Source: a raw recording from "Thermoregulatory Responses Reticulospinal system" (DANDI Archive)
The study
The authors image hindbrain and midbrain of larval zebrafish to ask how neurons there encode temperature and swimming. Reticulospinal neurons, which carry motor commands from brain to spinal cord, were backfilled with Texas Red dextran. A laser warms the head-fixed, tail-free fish along a random, slowly varying temperature wave.

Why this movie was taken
It is one plane (16 of 30, 3.5 µm steps) of one fish's stack, one recording of many, not chosen for its content. The fish is 6 days old, mitfa -/-; elavl3:H2B-GCaMP6s +/-. Two-photon, horizontal plane, tail end up; 1.04 µm pixels. Left: green is nuclear GCaMP6s, which brightens slowly with neuronal calcium; magenta is a still mean of the red channel (backfilled cells and axons plus any background speckle) and cannot change. Right: GCaMP6s rise above each pixel's 30th percentile, scaled by photon noise; drops below baseline are not shown. 168 frames, 0-490.3 s, about 2.9 s apart, each averaging 7 raw frames, so brief events are blurred. Temperature starts near 22.5 °C, reaches about 28.5 °C by 48-60 s, then varies between about 25 and 29 °C: lows near 170-190 and 380-400 s, highs near 255, 300 and 475 s. Tail movements were detected at 110, 200, 282 and 410 s; weak ones may be missed. Bleaching is uncorrected and no motion correction was added; focus drift or movement can change which cells look bright.

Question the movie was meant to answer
Does activity in this plane change with temperature or tail movements, and if so when and where?

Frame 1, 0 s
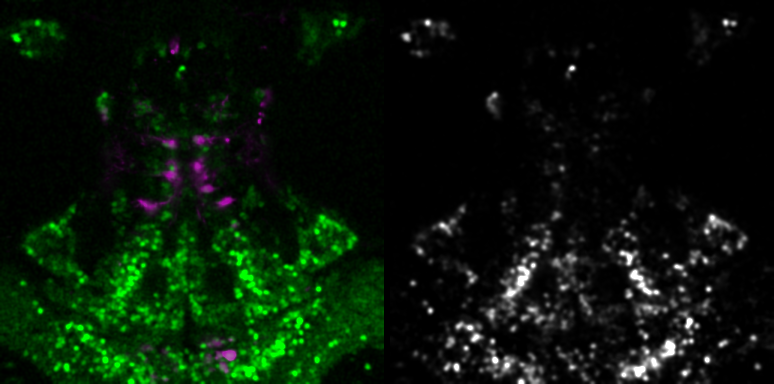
The larval hindbrain and midbrain turn sensory input, including skin and brain temperature, into swimming. Reticulospinal neurons form the last step, sending motor commands down axons to the spinal cord. Here their backfilled somata form roughly paired clusters beside the hindbrain midline, with processes running along it. A second labelled group lies further rostral near the midline, probably the midbrain nucleus of the medial longitudinal fasciculus. Around them, nuclear GCaMP6s marks the wider elavl3 neuron population, densest rostrally in longitudinal columns beside dark, nucleus-poor areas that are probably neuropil. The triangular groups on either side join the rostral hindbrain through continuous tissue, so they are probably lateral hindbrain or cerebellum rather than trigeminal ganglia, which lie outside the brain.

The experiment will warm and cool the fish to test which neurons follow temperature, its rate of change, or swimming.

At the cool start, near 22.5 °C, many neurons already sit far above their own low-calcium baseline. The rise is strongest in the rostral columns, the rostral-most cells and the triangular groups, on both sides, and weak among the caudal cells around the backfilled neurons. This could reflect cool-driven or ongoing activity, calcium left from a movement just before the recording, or a response to the onset of imaging; uncorrected bleaching would also raise early values. One frame cannot separate these.

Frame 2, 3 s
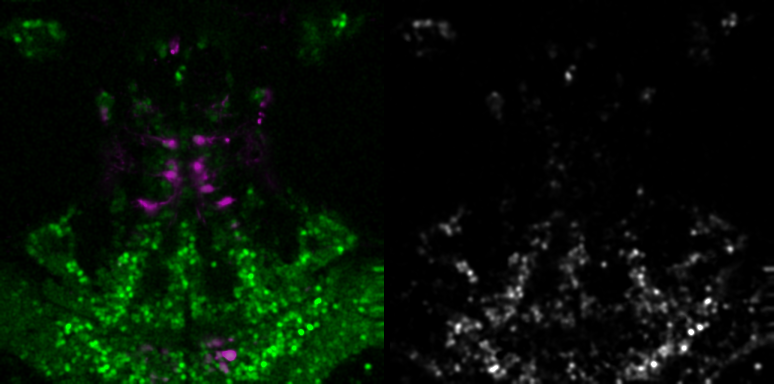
The brain most likely shifted slightly between these frames, so different neurons now lie in the imaged plane. Much of the apparent fall in activity may not be a calcium change. The bright rostral columns and lateral clusters fade on both sides, but the pattern of nuclei changes too. A lone nucleus appears inside one nucleus-poor area, a caudolateral cell group becomes visible opposite its partner, and the lateral clusters change outline. Nuclear GCaMP6s usually takes seconds to decay, so silenced neurons would be expected to dim in place, not be replaced by neighbours.

The tissue could be settling at the start of scanning or responding to a weak movement, though no tail movement was detected here. Some real decline, or early bleaching, may be mixed in. Some far-rostral neurons stay strongly above baseline. This weakens my earlier reading of the 0 s pattern as cool-driven or ongoing activity, because part of it may reflect a different focal position.

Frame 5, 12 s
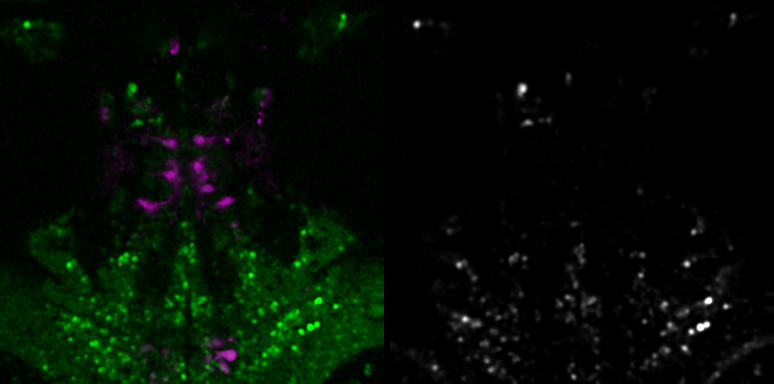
A small group of caudal hindbrain neurons, on one side only and just caudal to the main backfilled clusters, becomes active. Its nuclear GCaMP6s is faint at 3 s, climbs at 6 s, peaks around 9 s and stays strong at 12 s, brightest in its most caudal cells, with no matching rise across the midline. A build-up over several frames fits calcium accumulating in nuclei after firing. No tail movement was detected, so the group may be sensory, spontaneous or part of a lateralised motor circuit that has not reached threshold.

Most rostral neurons lose signal together. The typical bright nucleus drops to about a third of its excess within 3 s and to little more than a tenth by 6 s, while the fish has warmed by less than 1 °C, so calcium draining from earlier firing explains this better than warmth or slow bleaching. Focus drift contributes too: nuclei shift at 9 s and the lone nucleus in the neuropil disappears. A few rostrolateral neurons on the opposite side stay bright, so fading is not uniform.

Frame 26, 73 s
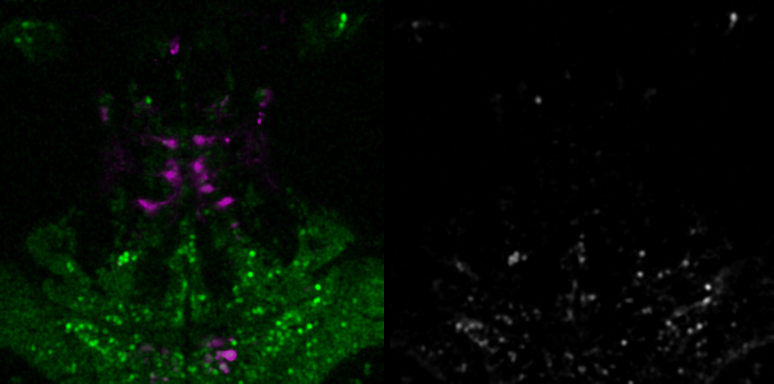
Two caudal hindbrain groups behave like a left-right pair. The group active at 9-12 s falls silent by 23 s as cells at nearly the mirror position become active instead. After a quiet spell the first group fires again, strongly, at 44-47 s, and by 50-53 s the activity has crossed the midline. With no tail movement detected, a slow turn or eye-movement circuit is plausible: larval zebrafish spontaneously alternate gaze, driven by an oscillating hindbrain population with a period near 20 s (PMC5608914), and eye-position cells lie in the caudal hindbrain (PMC4244806). Eyes were not recorded, the intervals are uneven, and focus jumps at several of these samples.

The steep warming to about 28.5 °C recruits no strong, widespread rise. The brightest nuclei gain only about 8-10% between 47 and 70 s, around the temperature peak, which could be a weak warm response or slight refocusing. The triangular lateral groups are weaker at 73 s than at 12 s. Responses are mixed: a few rostrolateral nuclei fade by 32 s while neighbours stay bright. Cells beside the rostral midline and in one caudolateral group, perhaps a cranial ganglion, wax and wane while nuclei shift, so focus probably explains some of this. The backfilled clusters show no clear activity.

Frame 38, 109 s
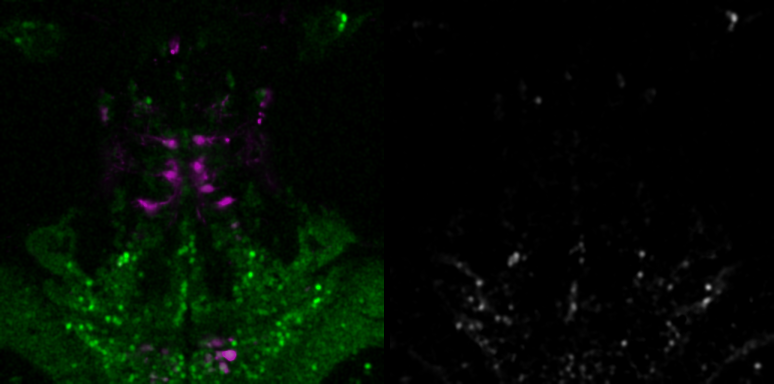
After the steep warming, the neurons show mainly sparse, separate activity rather than a shared thermal response. In the dense rostrolateral population on one side, individual nuclei light up around 91-97 s. One at the edge of the imaged field and another nearby fade in place by about 103 s, while a third persists to 109 s. Slow decay in place fits brief firing, perhaps spontaneous or sensory, better than a plane shift.

In the caudal hindbrain, one of the two mirror groups rises at 76-79 s, is quiet from 85 to 97 s, and rises again at 100-103 s. Its partner stays silent throughout, so strict left-right alternation looks less likely.

On the opposite side, rostrolateral cells strengthen by 109 s, as do cells along the rostral midline. This could be activity, but slight changes in tissue outline suggest focus contributes. A tail movement is logged at 110 s, too close to separate preparation from motion. The backfilled clusters and the triangular lateral groups stay quiet.

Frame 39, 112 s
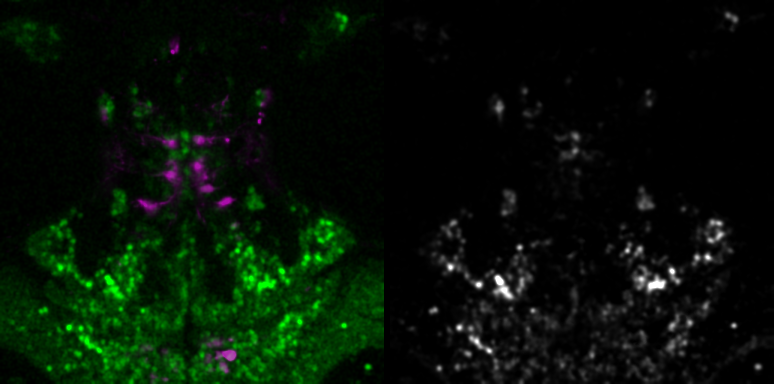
The swim logged at 110 s coincides with the broadest signal rise since the start, probably motor recruitment, although the brain also moved. On both sides, the rostral columns, the triangular lateral groups and paired cell groups just lateral to the backfilled clusters brighten within one 3 s sample. Cells along the midline between the caudal backfilled neurons more than double their signal, as strongly as the paired groups, without filling the medial backfilled somata. A smaller lateral pair farther caudally also lights up, and on one side the glow overlaps a backfilled profile there: a candidate labelled descending neuron, or an unlabelled neighbour.

A swim could drive such a bilateral response through motor-related activity and sensory feedback, and nuclear calcium can rise this fast. However, a bright pair of nuclei in one rostral column and the rostral midline strip, both strong at 109 s, vanish or fade sharply, while whole cell groups become visible nearby. Slow nuclear GCaMP decay makes such replacement hard to explain by silencing alone, so a depth shift likely contributes. Decay in place would favour calcium; an abrupt return of the old pattern would favour movement.

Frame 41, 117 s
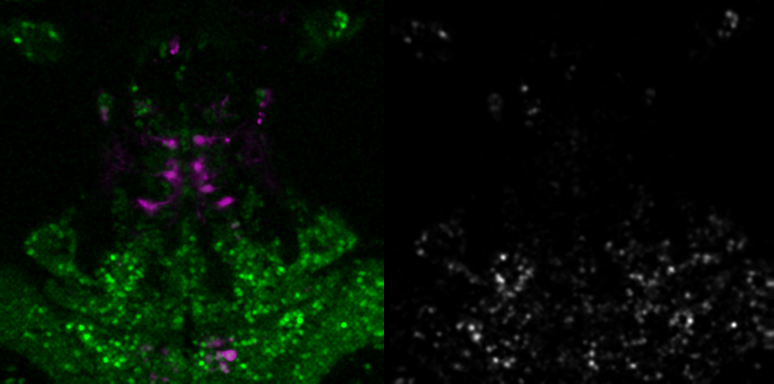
The response around the swim decays largely in place, while the imaged plane settles. From 112 to 117 s the nuclei that lit up dim together: the typical one keeps about two-thirds of its rise at 115 s and about a third at 117 s. The columns, triangular lateral groups and caudal midline cells all follow this course, and a few column nuclei outlast it. That fits nuclear calcium draining after a brief bilateral burst; another nuclear-targeted GCaMP, slower than its untargeted form, halves in about 2 s (PMC4244806).

The tissue changes as well. By 117 s the paired groups are close to baseline even in raw GCaMP6s, the triangular groups show a hollower outline, the dark cleft between hindbrain and midbrain sharpens, and new nuclei appear rostrolaterally, including a ring-shaped group on one side. Refocusing therefore adds to this step and may hasten the paired groups' fall, but most bright nuclei can still be found in the same places. Swim-related activity is the better explanation for the bulk of the response, with its exact size uncertain. The medial backfilled neurons show no clear response.

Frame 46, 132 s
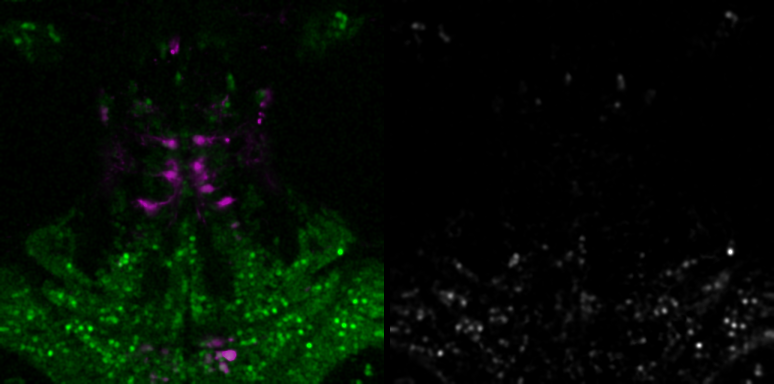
A compact group of rostrolateral neurons at the field's edge fires together on one side, probably a local ensemble within the optic tectum or neighbouring midbrain. Several nuclei brighten sharply between 117 and 120 s while the surrounding tissue changes little. They fade in place, to about three-quarters of their peak at 123 s and under half at 126 s, and a second set of nuclei slightly more medial is bright at 129-132 s. That time course fits calcium bursts better than refocusing. The burst comes about 10 s after the swim, with no new tail movement detected; the opposite edge shows only a weaker, more diffuse rise that peaks around 129 s. A spontaneous or sensory origin is more likely than a motor one.

Elsewhere, the rostral columns and triangular lateral groups weaken gradually on both sides, as calcium decay would predict. Slow drift also contributes, because the ring-shaped group disappears and midline tissue changes. One nucleus at the rostrolateral margin of one triangular group strengthens from 129 to 132 s. One of the two caudal hindbrain mirror groups fires from 126 s, peaking at 129 s. The backfilled neurons remain quiet.

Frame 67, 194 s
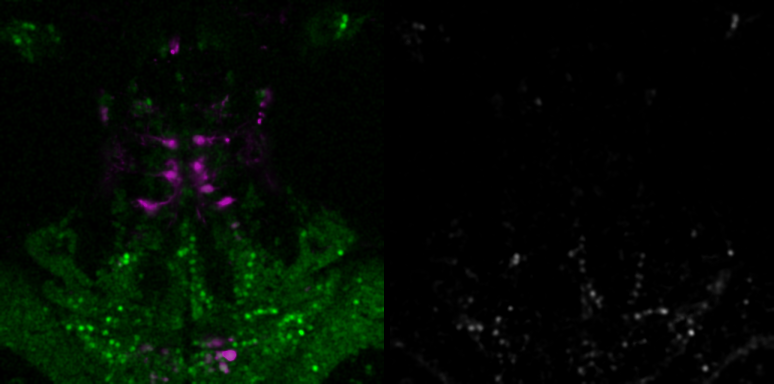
Cooling toward 25 °C does not restore the widespread high signal of the cool start. The many rostrolateral neurons, probably tectal, that stood out on both sides at 132 s fade between about 153 and 173 s and stay sparse at 194 s. Direct thermal dimming would predict the opposite during cooling, so quieting, bleaching or drift is more likely. Most neurons of the triangular lateral groups also stay quiet, giving no sign of a cool response there.

Medially the trend differs: neurons along the rostral midline and the inner edges of the columns beside neuropil strengthen, clearest at 182 s and partly persisting at 194 s. They could prefer cool, but the ring-shaped group returns too, so refocusing may have brought some into view. One pair of lateral neurons peaks at 153 s, and one of them brightens again at 182 s. The nucleus at the margin of one triangular group is bright at 132 s, weak by 141 s, and bright again at 173 s, so neither follows the slow cooling. The backfilled neurons show no clear response.

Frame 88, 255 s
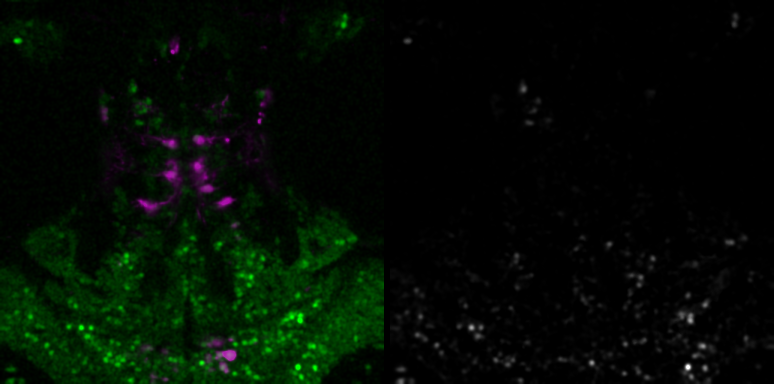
The swim logged at 200 s probably recruits neurons on both sides, more weakly but more cleanly than at 110 s. Nuclei in the rostral columns and triangular lateral groups rise by about a fifth and peak at 203 s. The typical responding nucleus is down to about half its rise at 206 s and a quarter at 208 s, while most nuclei keep their places, as calcium decay predicts. The paired groups beside the backfilled clusters hardly change, and the backfilled neurons show no clear response.

As the fish warms, rostrolateral neurons at one edge of the field, probably tectal, fire two separate one-sided bursts. The first lights many nuclei at 211 s and is nearly gone by 217 s; the second, at 235 s, is larger, involves partly different nuclei and has mostly faded by 244 s. No swim was detected, so they look ensemble-like rather than thermal. A nucleus at the inner corner of one triangular group stays bright from 206 to 247 s but fades by 255 s, near the temperature peak, so it does not simply follow warmth. One caudal hindbrain mirror group activates again, peaking at 252 s and still raised at 255 s, and scattered rostral nuclei rise, possibly from heat or refocusing.

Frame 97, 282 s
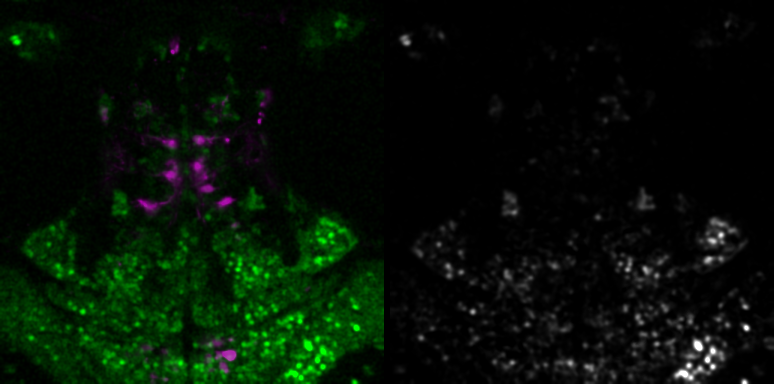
Probable tectal neurons burst at the field's lateral edges, first on one side at 258-261 s and then on the other at 264-267 s. Both bursts largely fade by 270 s in otherwise stable tissue, leaving some bright nuclei. This looks like separate local ensembles, spontaneous or sensory, rather than shared heating. The one-sided caudal hindbrain group active at 255 s weakens by 258 s and is quiet by 264 s.

A compact group of rostrolateral midbrain neurons on one side rises sharply at 279 s, one sample before the logged swim and before the other responding groups. It could be a trigger or preparatory signal, or a chance ensemble burst. At 282 s it is brighter still, and now the triangular lateral groups brighten on both sides, one more strongly, with the paired groups lateral to the backfilled clusters and the rostral columns. The same paired groups rose at 112 s, so they probably carry swim-related activity, though each swim may also shift the brain similarly. Nuclei now fill one triangular group's dark centre, which could be firing or some refocusing; the dark gap beside it stays in place. These groups were quiet near the 255 s temperature peak, so warmth alone explains this poorly. The backfilled neurons show no clear response.

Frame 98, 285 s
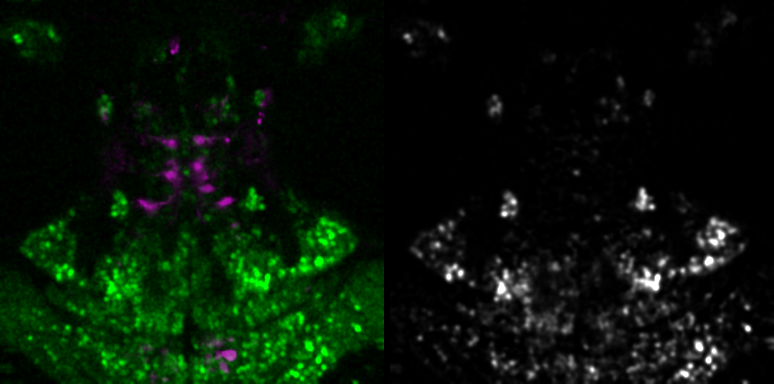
Within one sample after the logged swim, the hindbrain and midbrain show a stronger, strikingly symmetric response, best explained by calcium accumulating after swim-related firing. The paired groups lateral to the backfilled clusters reach three to four times their resting signal, in the same positions and outlines as at 282 s, and a smaller lateral pair farther caudally rises with them. A compact set of nuclei in each rostral column rises sharply too. These populations also rose at the 110 s swim, so their recurrence strengthens a link to swimming. Whether they carry motor commands, sensory feedback or arousal cannot be told.

A row of nuclei lights up along one triangular group's rostral edge and on toward the neighbouring column, while the dark gap between them keeps its shape, so this looks like recruitment rather than a new plane. Some movement still contributes, as rostrolateral nuclei give way to smoother tissue. The compact rostrolateral group stays bright but passes its peak. The caudolateral groups also strengthen. The medial backfilled somata show no clear rise, but the backfilled profile in the small caudal lateral pair on one side brightens with its neighbours, as at 112-115 s: a candidate recruited descending neuron, not proven.

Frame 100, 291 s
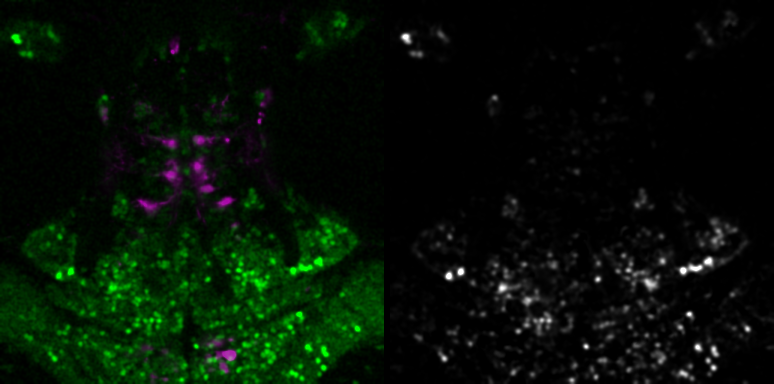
The swim-associated response in the hindbrain and midbrain holds for one more sample and then decays in place on both sides. The typical responding nucleus keeps almost nine-tenths of its rise at 288 s and just under half at 291 s; the paired groups lateral to the backfilled clusters fall to about a third of theirs, faster than the triangular lateral groups and the columns. The same nuclei stay recognisable while they dim, few new ones appear, and the dark gap beside the triangular group keeps its shape. This drop is no faster than that of the tectal bursts seen earlier without any swim, so nuclear calcium draining after firing explains it, with movement a minor contribution. That strengthens the 285 s reading of a symmetric, swim-related response.

Not all cells fall equally. The row of nuclei along one triangular group's rostral edge stays bright, two at the other's matching corner stand out, and one caudolateral cell brightens by 291 s. They could be prolonged post-swim activity or sensory firing. The medial backfilled neurons still show no clear response.

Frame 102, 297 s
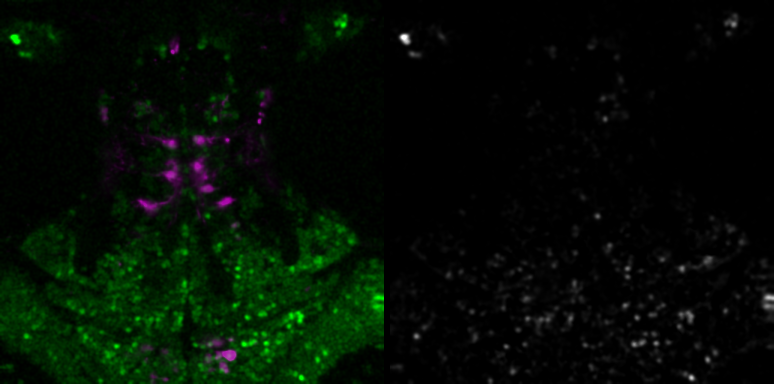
As the fish nears the roughly 300 s temperature peak, most of its midbrain and rostral hindbrain neurons quiet rather than being recruited by warmth. From 291 to 297 s, the row of nuclei along one triangular group's rostral edge and the pair at the other's matching corner dim without moving, as do many column neurons; by 297 s the typical responding nucleus keeps only about a tenth of its swim-linked rise. Fading in place, step by step, supports calcium draining after a real burst. Some nuclei change by 297 s, so a slight focal shift may hasten the last step.

Two bright spots appear at the rostrolateral edge on one side at 297 s. They could start another probable tectal burst; they look streaked, but active nuclei at this margin have looked streaked before. The caudolateral cell stays active, its opposite group brightens, and a few caudal hindbrain cells rise weakly on one side. The backfilled neurons show no clear response.

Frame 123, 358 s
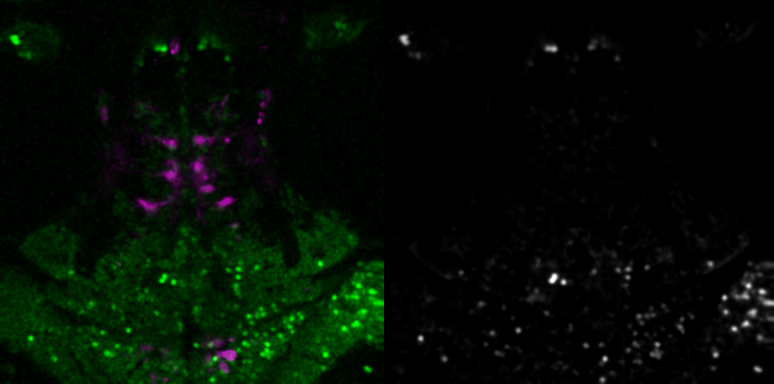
As the fish cools from the 300 s peak, most of its midbrain and rostral hindbrain neurons stay quiet, and no broad cool response appears. Tissue outlines change less from sample to sample than around the swims, but the plane drifts slowly and the nucleus-poor areas beside the rostral midline close.

Probable tectal ensembles at the field's edges still fire separately: a small burst on one side at 338-344 s weakens by 346 s, and a much larger one lights the opposite edge at 358 s. No swim was detected, so spontaneous or sensory drive is likelier than motor. In the caudal hindbrain, one of the two mirror groups fires a one-sided burst at 332-338 s.

In the caudal-most hindbrain, paired groups flanking the midline come into view and brighten in step with the drift, so their slow appearance is probably new cells entering the plane. Faster changes ride on it, one side leading at 317 s and the other at 329 s, but these do not show a clear alternation.

One nucleus at a triangular lateral group's rostral margin and a short row in the neighbouring column stay bright in place from 305 to 358 s; either could be tonically active or simply bright. A few rostral hindbrain nuclei on the other side activate at 358 s. The backfilled neurons show no clear response.

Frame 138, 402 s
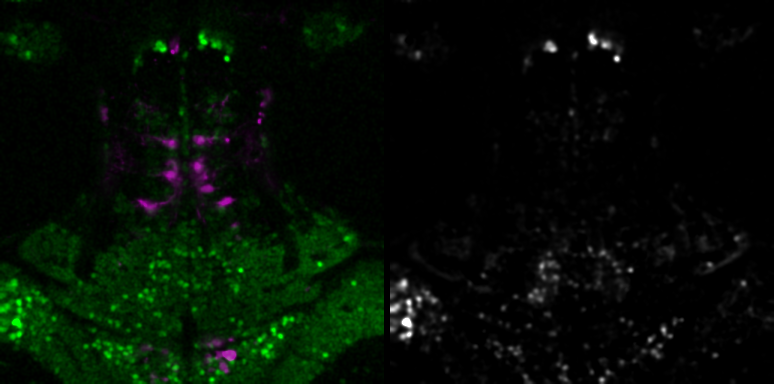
As the fish reaches its second temperature trough (about 380-400 s), no clear cool response stands out. Signal builds in the medial columns on both sides of the rostral midline by 382 s and persists to 402 s, broadly as in the 182 s trough, which would suit cool-preferring neurons. But the nucleus-poor areas there have filled in and the midline cleft widens, so the plane now cuts a different depth and newly entering cells are the simpler explanation.

The caudal-most paired groups also fill in by 382 s and stay bright through 402 s, again as drift would produce, so their activity cannot be tied to cooling. The two caudal hindbrain mirror groups nearer the backfilled clusters do fire: one nucleus on one side at 367-373 s, then several across the midline at 379-385 s, largely fading by 388 s. Such brief one-sided bursts, first on one side and then the other, again suit a slow left-right circuit.

The probable tectal burst seen at 358 s decays by 373 s. The opposite edge has a smaller burst at 370 s and a large one at 402 s, again with no swim detected. The triangular lateral groups and backfilled neurons show no clear response.

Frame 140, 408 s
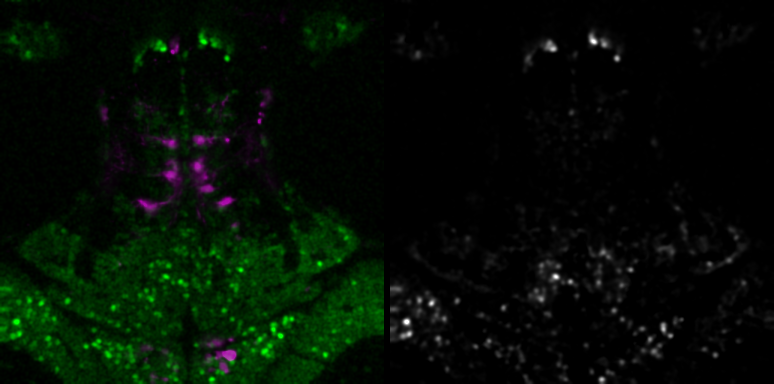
The hindbrain and midbrain show no clear build-up before the swim logged at 410 s. The backfilled neurons stay quiet. The paired groups lateral to them, which brightened around the 110 and 282 s swims, are not raised, but their resting signal has faded as the plane drifted, so this is a weak test of whether they ramp up beforehand.

The large one-sided burst, probably tectal, drains instead. Its nuclei dim in place through 405 and 408 s, the brightest lasting longest, as expected for nuclear calcium after brief firing.

The caudal-most paired groups stay bright, but their balance changes: cells on the stronger side weaken by 408 s while the lateral arm of the other group strengthens. This mildly suits a left-right bias, without clear alternation, and drift is still moving these groups through the plane.

The medial columns keep their signal near the trough, and one nucleus there brightens by 405 s. A bright cell at one triangular group's lateral tip fades by 408 s, but the group's texture changes too, so a slight focal shift may contribute.

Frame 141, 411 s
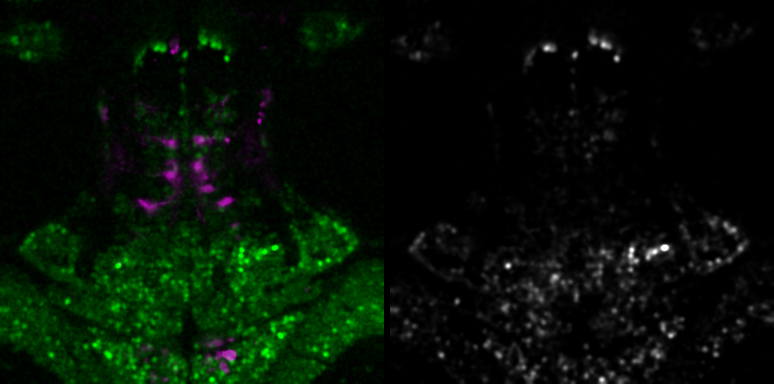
The swim logged at 410 s again coincides with a broad rise across the hindbrain and midbrain, probably swim-related calcium mixed with a shift of the brain. The rise is lopsided: a short row of nuclei in one rostral column, beside the dark gap next to the triangular lateral group, goes from faint to very bright within one sample, while the opposite column gains mainly one strong nucleus. The triangular groups brighten along their rims on both sides, more on the side with the row, which could be motor-related activity or sensory feedback.

The dark gap keeps its shape, but many nuclei change at once and the rims become more granular, so some refocusing contributes. The nuclei of the one-sided tectal burst drop to about a fifth of their peak, a fall within the range of earlier bursts.

The paired groups lateral to the backfilled clusters rise only slightly, unlike at 112 and 285 s, but they now lie largely out of the plane, so this says little about their link to swimming. The caudal-most pairs stay bright, joined by a midline cell. The medial backfilled neurons show no clear response.

